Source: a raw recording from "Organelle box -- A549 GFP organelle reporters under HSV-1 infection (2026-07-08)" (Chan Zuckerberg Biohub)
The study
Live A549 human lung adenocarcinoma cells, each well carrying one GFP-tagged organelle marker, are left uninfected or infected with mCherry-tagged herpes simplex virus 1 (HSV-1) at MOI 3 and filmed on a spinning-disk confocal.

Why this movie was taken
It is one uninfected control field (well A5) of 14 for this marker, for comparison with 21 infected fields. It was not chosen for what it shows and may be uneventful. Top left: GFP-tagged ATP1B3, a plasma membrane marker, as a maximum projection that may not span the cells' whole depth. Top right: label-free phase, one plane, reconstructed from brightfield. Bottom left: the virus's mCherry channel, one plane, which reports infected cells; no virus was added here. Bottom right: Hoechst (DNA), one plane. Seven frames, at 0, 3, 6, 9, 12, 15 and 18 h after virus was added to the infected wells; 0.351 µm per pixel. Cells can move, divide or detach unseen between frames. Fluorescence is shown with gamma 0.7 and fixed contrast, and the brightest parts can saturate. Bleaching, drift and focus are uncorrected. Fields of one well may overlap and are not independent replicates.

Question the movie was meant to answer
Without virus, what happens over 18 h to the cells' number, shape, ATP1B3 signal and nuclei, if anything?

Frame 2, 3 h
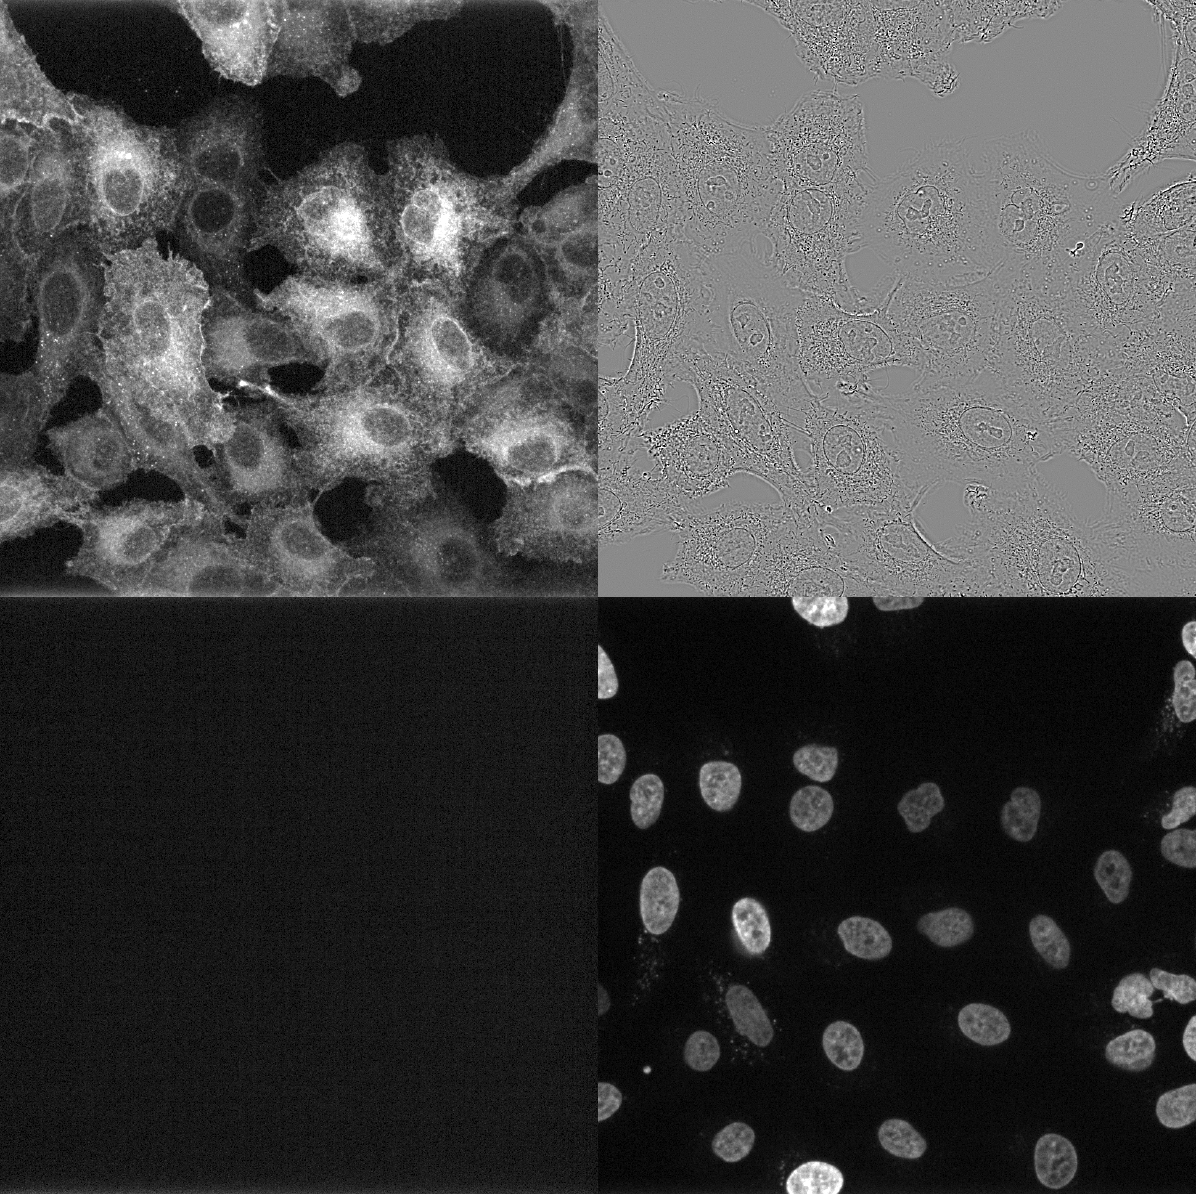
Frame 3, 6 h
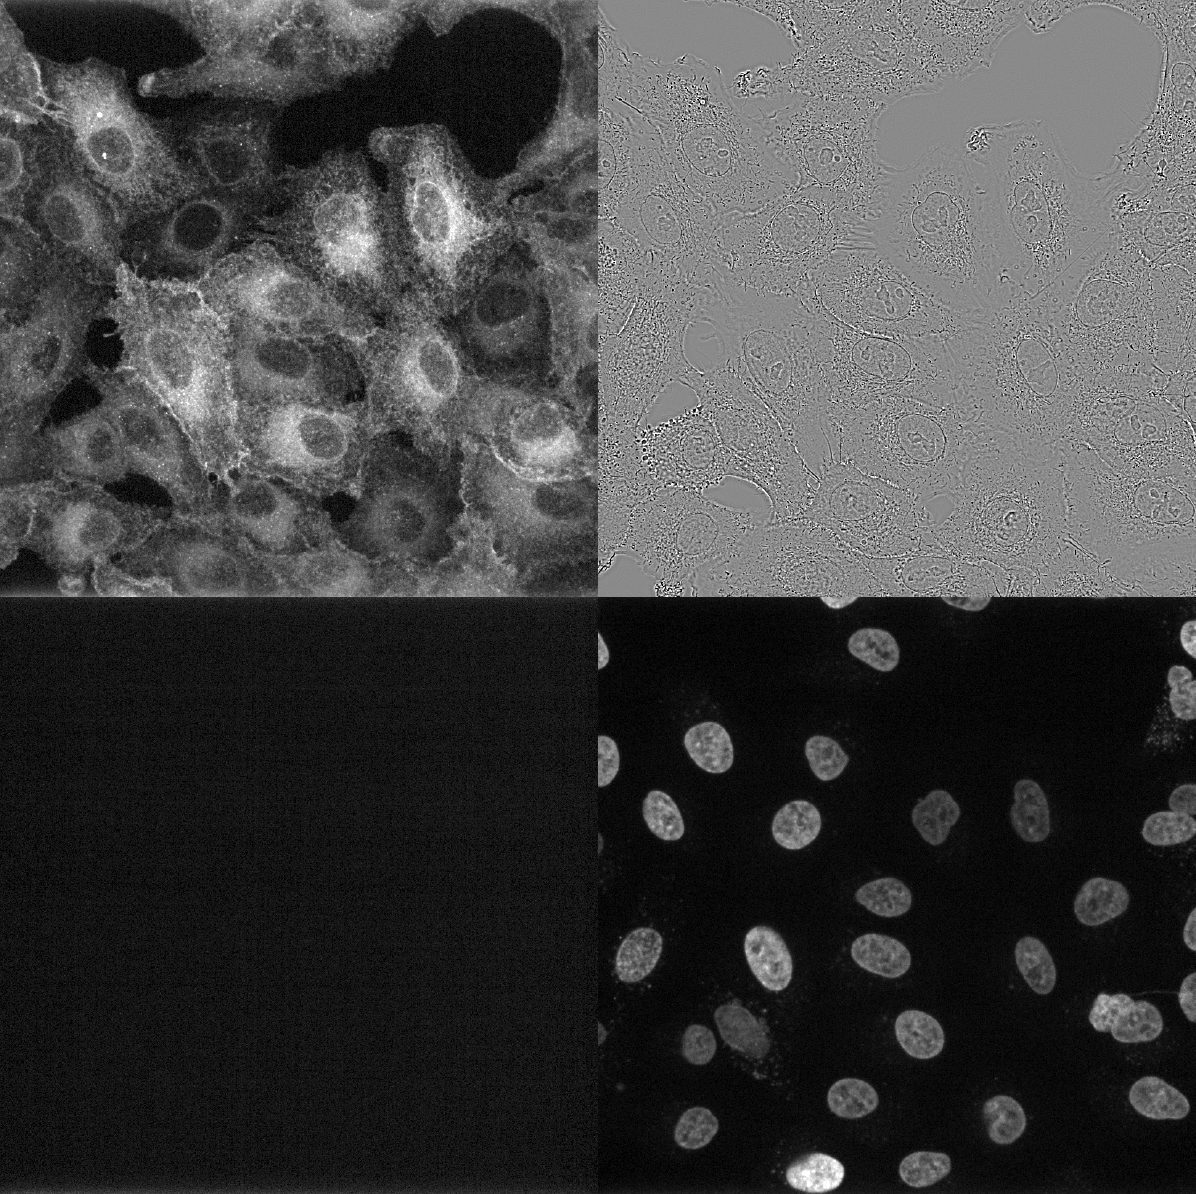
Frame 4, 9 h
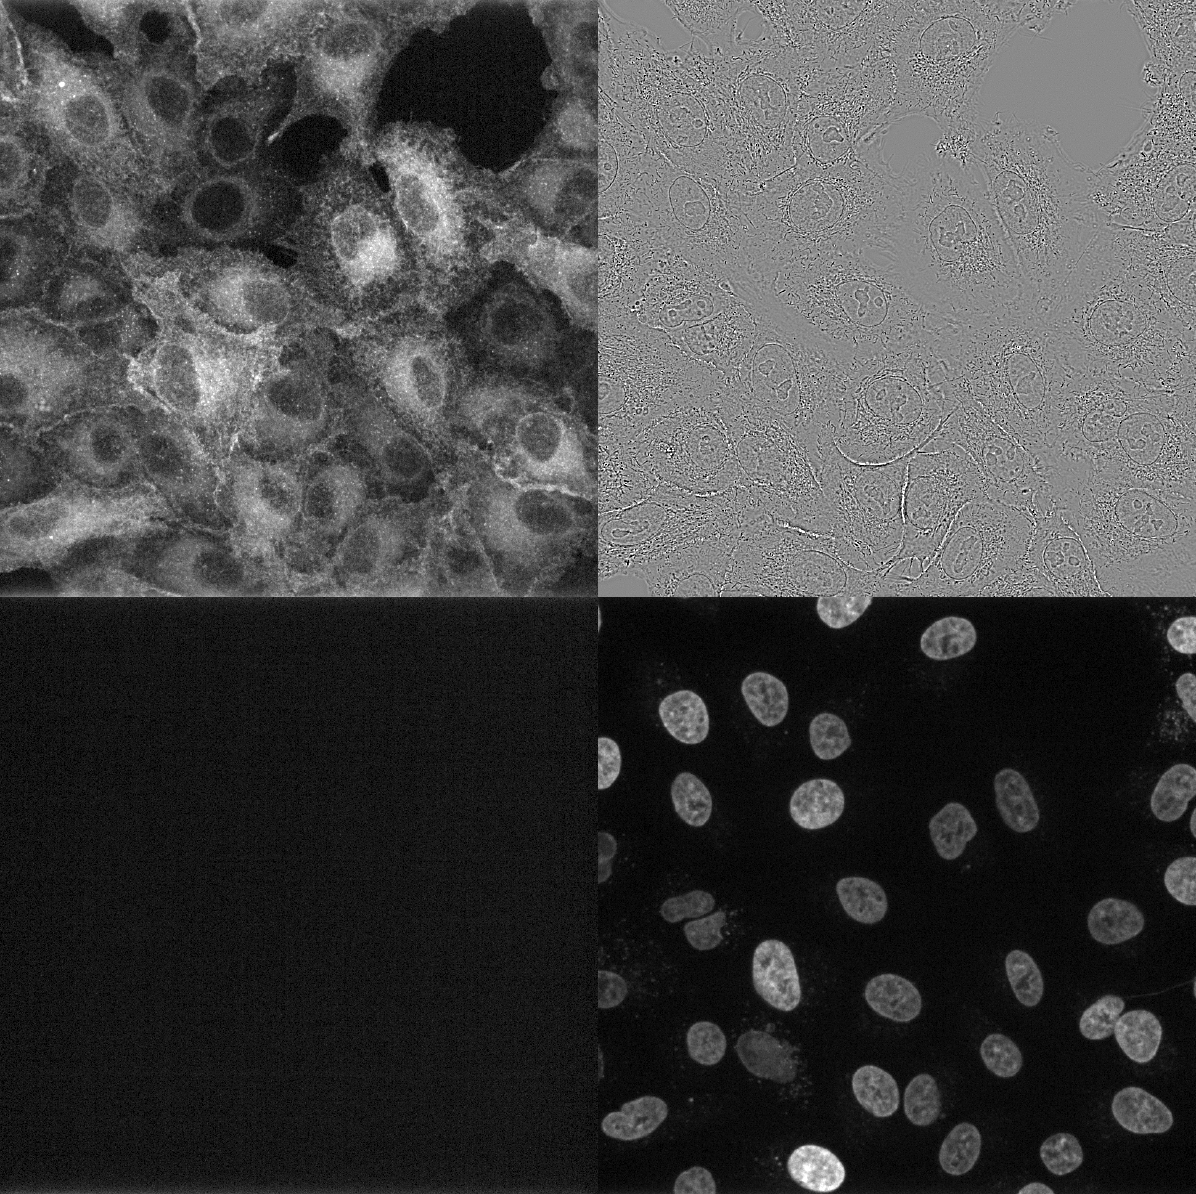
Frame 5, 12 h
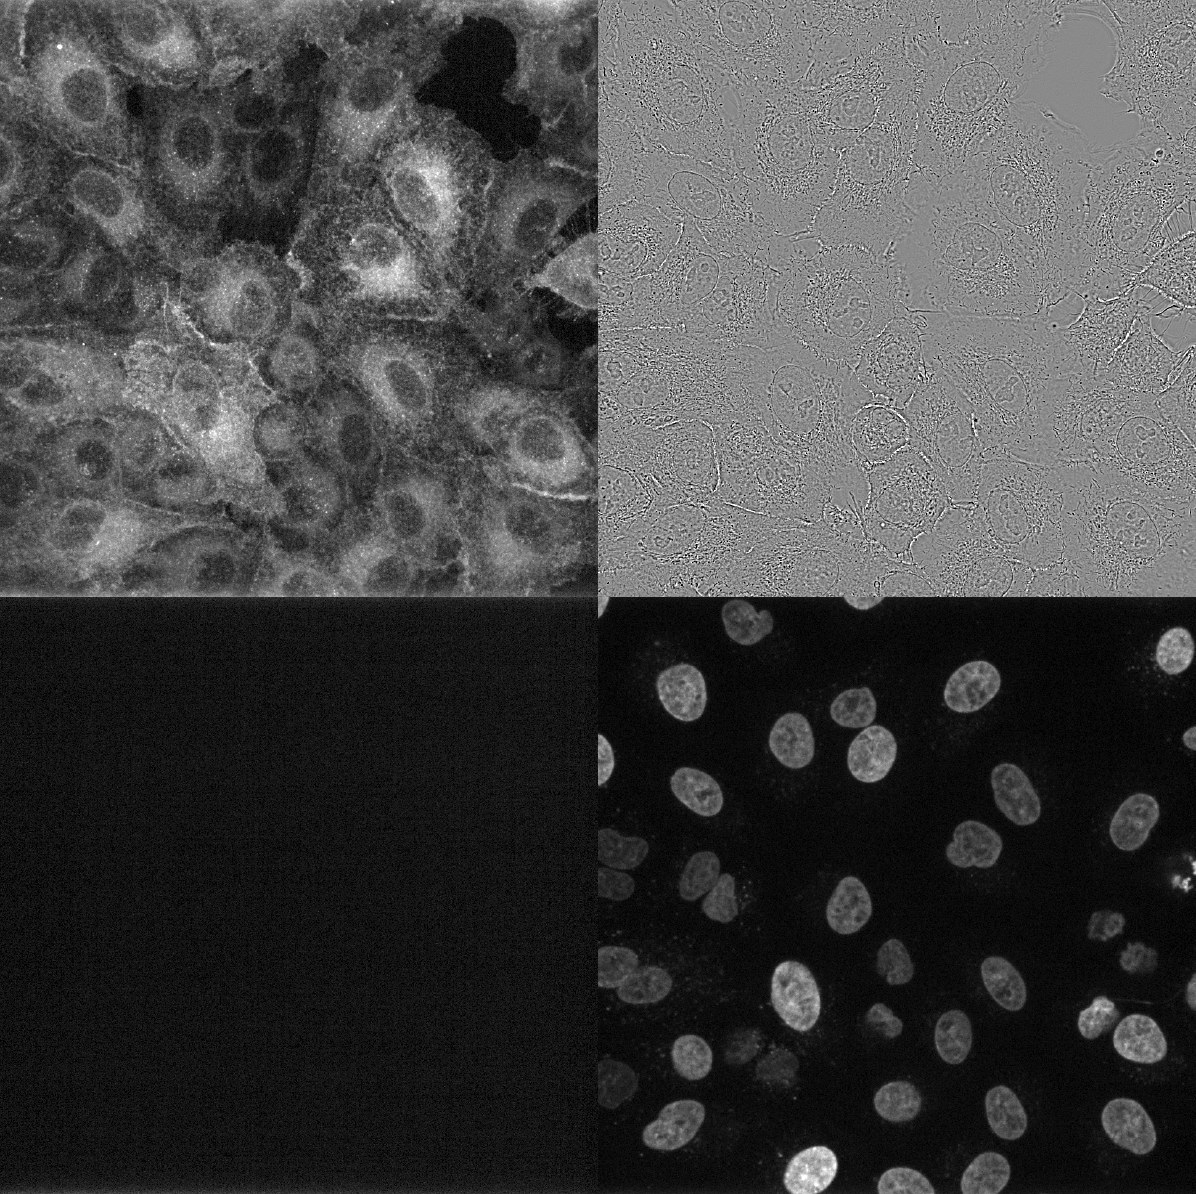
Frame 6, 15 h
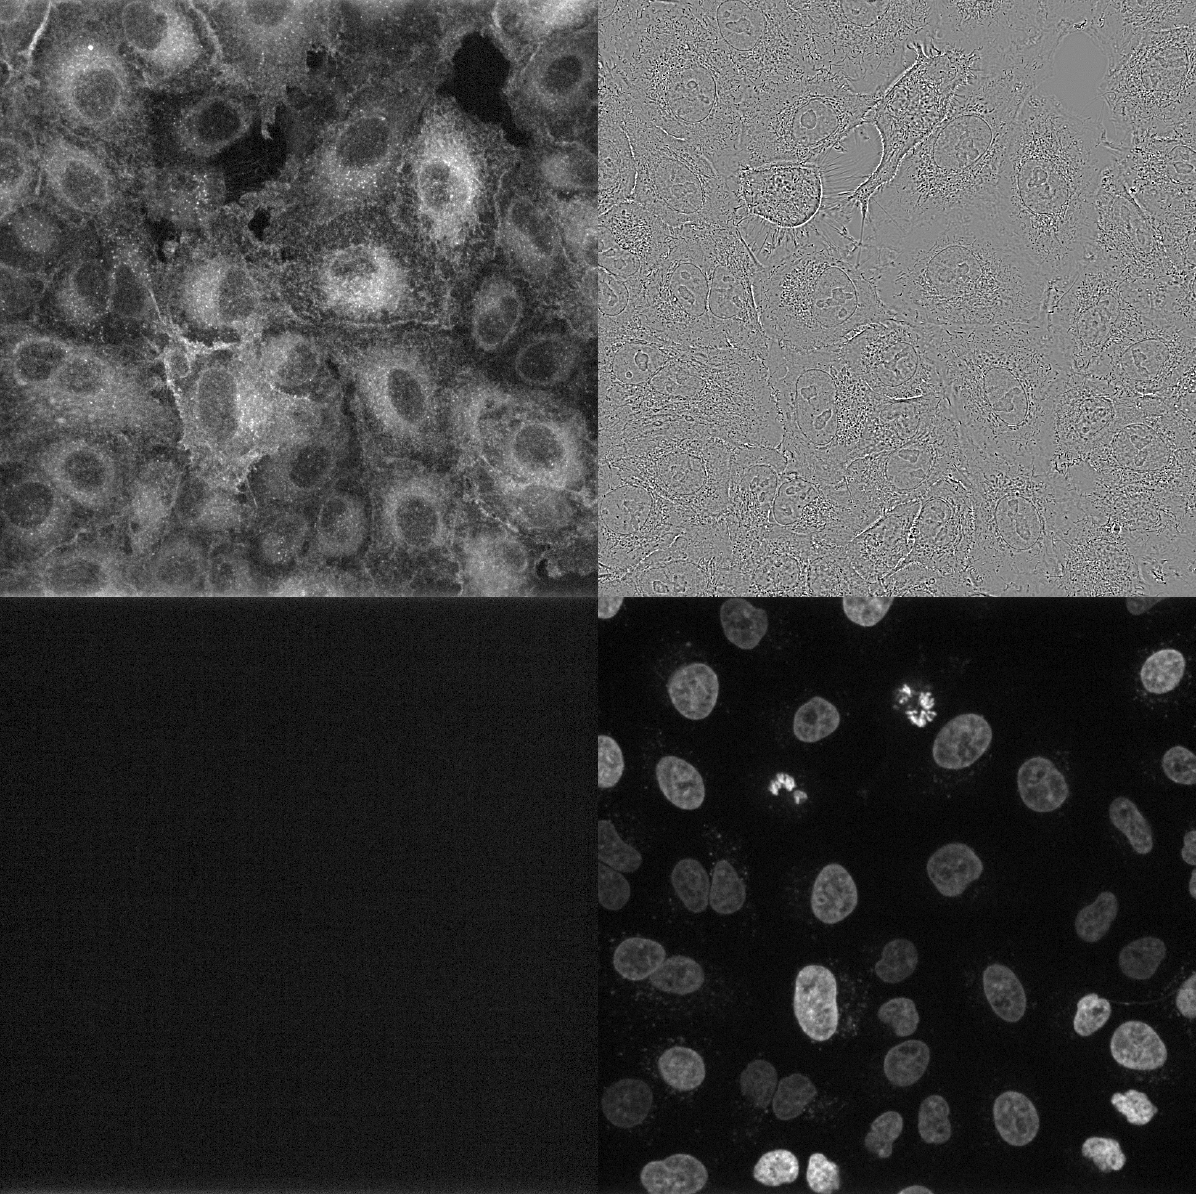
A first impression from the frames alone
Probable interphase chromatin bridge lasting at least 12 h. Seen: short Hoechst strands join two lobulated nuclei at 3 h. They become one thread about 18 µm long by 6 h, persist to 15 h, and leave a fainter strand of about 13 µm at 18 h as the nuclei come nearer. Known: chromatin bridges can stay unbroken into the next interphase (PMC8505897). Inference: an unbroken bridge from a faulty division just before filming, stretched and slackened as the daughters crawl. It arose without virus, so infected wells need this background rate before nuclear bridging is blamed on HSV-1. The single plane cannot prove continuity, and the 18 h strand is weak.

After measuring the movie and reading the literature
DNA thread ties two nuclei for hours
In one uninfected field of lung cancer cells, two neighbouring nuclei, probably sisters from a faulty division, are joined by a DNA-stained thread in six of seven pictures, from 3 to 18 hours, although the thread is faint in places at 12 and 18 hours.

The tests this claim most needs, a z-stack for continuity and filming of the division, cannot be run here. One test came out against continuity: at 12 h, 37% of the traced thread, including one 7.4 µm run, is not above local background.

What is seen is one pair of nuclei in one uninfected field. In six of seven frames, 3 to 18 h, a thin Hoechst-stained thread joins them. It starts as short strands, measures 17-18 µm at 6 h, at least 24 µm at 9 h, 26-29 µm at 12 and 15 h, and 14-15 µm at 18 h. Its ridge contrast beat every other nucleus pair in the field at 6, 9, 12 and 15 h (0 of 55, 74, 94 and 118) and all but 1 of 139 at 18 h; the thread's ends were placed by hand. Random background paths matched it in at most 2 of 400 per frame. A cruder pair test on brightness alone went against it, with 4 to 9 other pairs as bright, but it was dominated by the image border and touching nuclei. The same automatic detector finds a plain bridge in C5_7, and finds this thread at 12 and 15 h only.

The reading is an interphase chromatin bridge from an earlier division. This is inferred: sisterhood, continuity and nuclear identity across 3 h gaps were judged by eye. I hold 88% for a bridge and 70% for unbroken from 3 to 15 h. The nuclei look normally convex at 15 and 18 h, so lasting deformation is not claimed. The cause is untested; dye with light is possible.

Long-lasting threads appeared in none of four other usable movies. Short ones did: infected C5_7 at 9 h, following a mitotic figure at 6 h, in a cell without mCherry yet, and uninfected D5_1 at 0 and 3 h. D5_7 is ambiguous. No rate, and no comparison of infected with uninfected wells, follows.

Hoechst is a single plane, so maximum projection cannot have made the thread; a plane can hide part of it or make a fold look like a thread. Gamma 0.7 and reduction in size brighten and blur it, but do not create a line that reappears in six frames. Edge cropping hides the right nucleus at 0 and 9 h.

The nearest paper I opened, PMC7347108, shows induced bridges with a median life near 10 h, stretching far and with retracting slack segments; PMC8505897 and PMC4718638 show persistence into G1. What remains new is one uninduced example in A549, observed for 12-15 h. Shortening from 15 to 18 h might be an intact bridge drawn back into a nucleus, but breakage or loss from the plane fit equally well.

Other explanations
1. Bridge broken with remnants aligned, or partly out of plane, at 12 h or 18 h: about 30% for some frame; 12 h has the 7.4 µm weak stretch, but 15 h is continuous above background, favouring out of plane at 12 h. 2. Debris, retraction fibre or stained extracellular strand: about 6%; no GFP ridge, joins the nuclei in six frames. 3. Nuclear fold or tubular extension: about 5%; untestable without lamin or z-stack. 4. Display, compression or projection artefact: under 1%; Hoechst is one plane. 5. Cause: Hoechst with light, spontaneous fusion or catenation, all untested; SiR-Hoechst causes bulky bridges joining most chromatids (PMC10509460), unlike this one thread.

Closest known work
PMC7347108 (opened passages), nearest: induced bridges visible by DNA stain last many hours into interphase, median about 10 h from the end of mitosis, reach hundreds of µm, with taut and slack segments and retraction of slack. Same: hours-long bridge stretched between moving cells. Differs: induced, GFP-BAF; here no inducer, A549, Hoechst every 3 h. Left as new: only one uninduced example in A549. PMC8505897 (opened): some induced bridges persist into interphase (9.79% of G1 cells), most break in mitosis. PMC4718638 (opened): many bridges persist into early G1. PMC12528419 (opened): bridged nuclei deformed and under tension; stretched and loose bridges told apart by DNA staining. PMC12940321 (opened): review, 30-50% of bridges resolve after several hours. PMC7652394 (opened): defined sister fusion gives X-chromosome bridges between neighbouring cells. PMC10509460 (opened): SiR-Hoechst bridges. PMC10131833 (search opening only).

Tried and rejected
Whole-field ridge detector: swamped by puncta, no rate. Flank-SD test and first null: flawed as stated; its 18 h sum of 0.63 is not used. Pair brightness null: went against the thread, but dominated by border and touching nuclei; replaced by a check, both reported. A check's automatic hits elsewhere (0-2 per frame) were not each inspected. Its hand-traced controls failed in D5_1 (ridge -4.7) and C5_7 (0.9), because the neck is short and flanked by nuclei or my coordinates were off; C5_7 was recovered automatically, D5_1 was not, so D5_1 rests on eye and the row profile (minimum 45 grey levels at 0 h). Bridge canal in GFP for the main pair: not found.

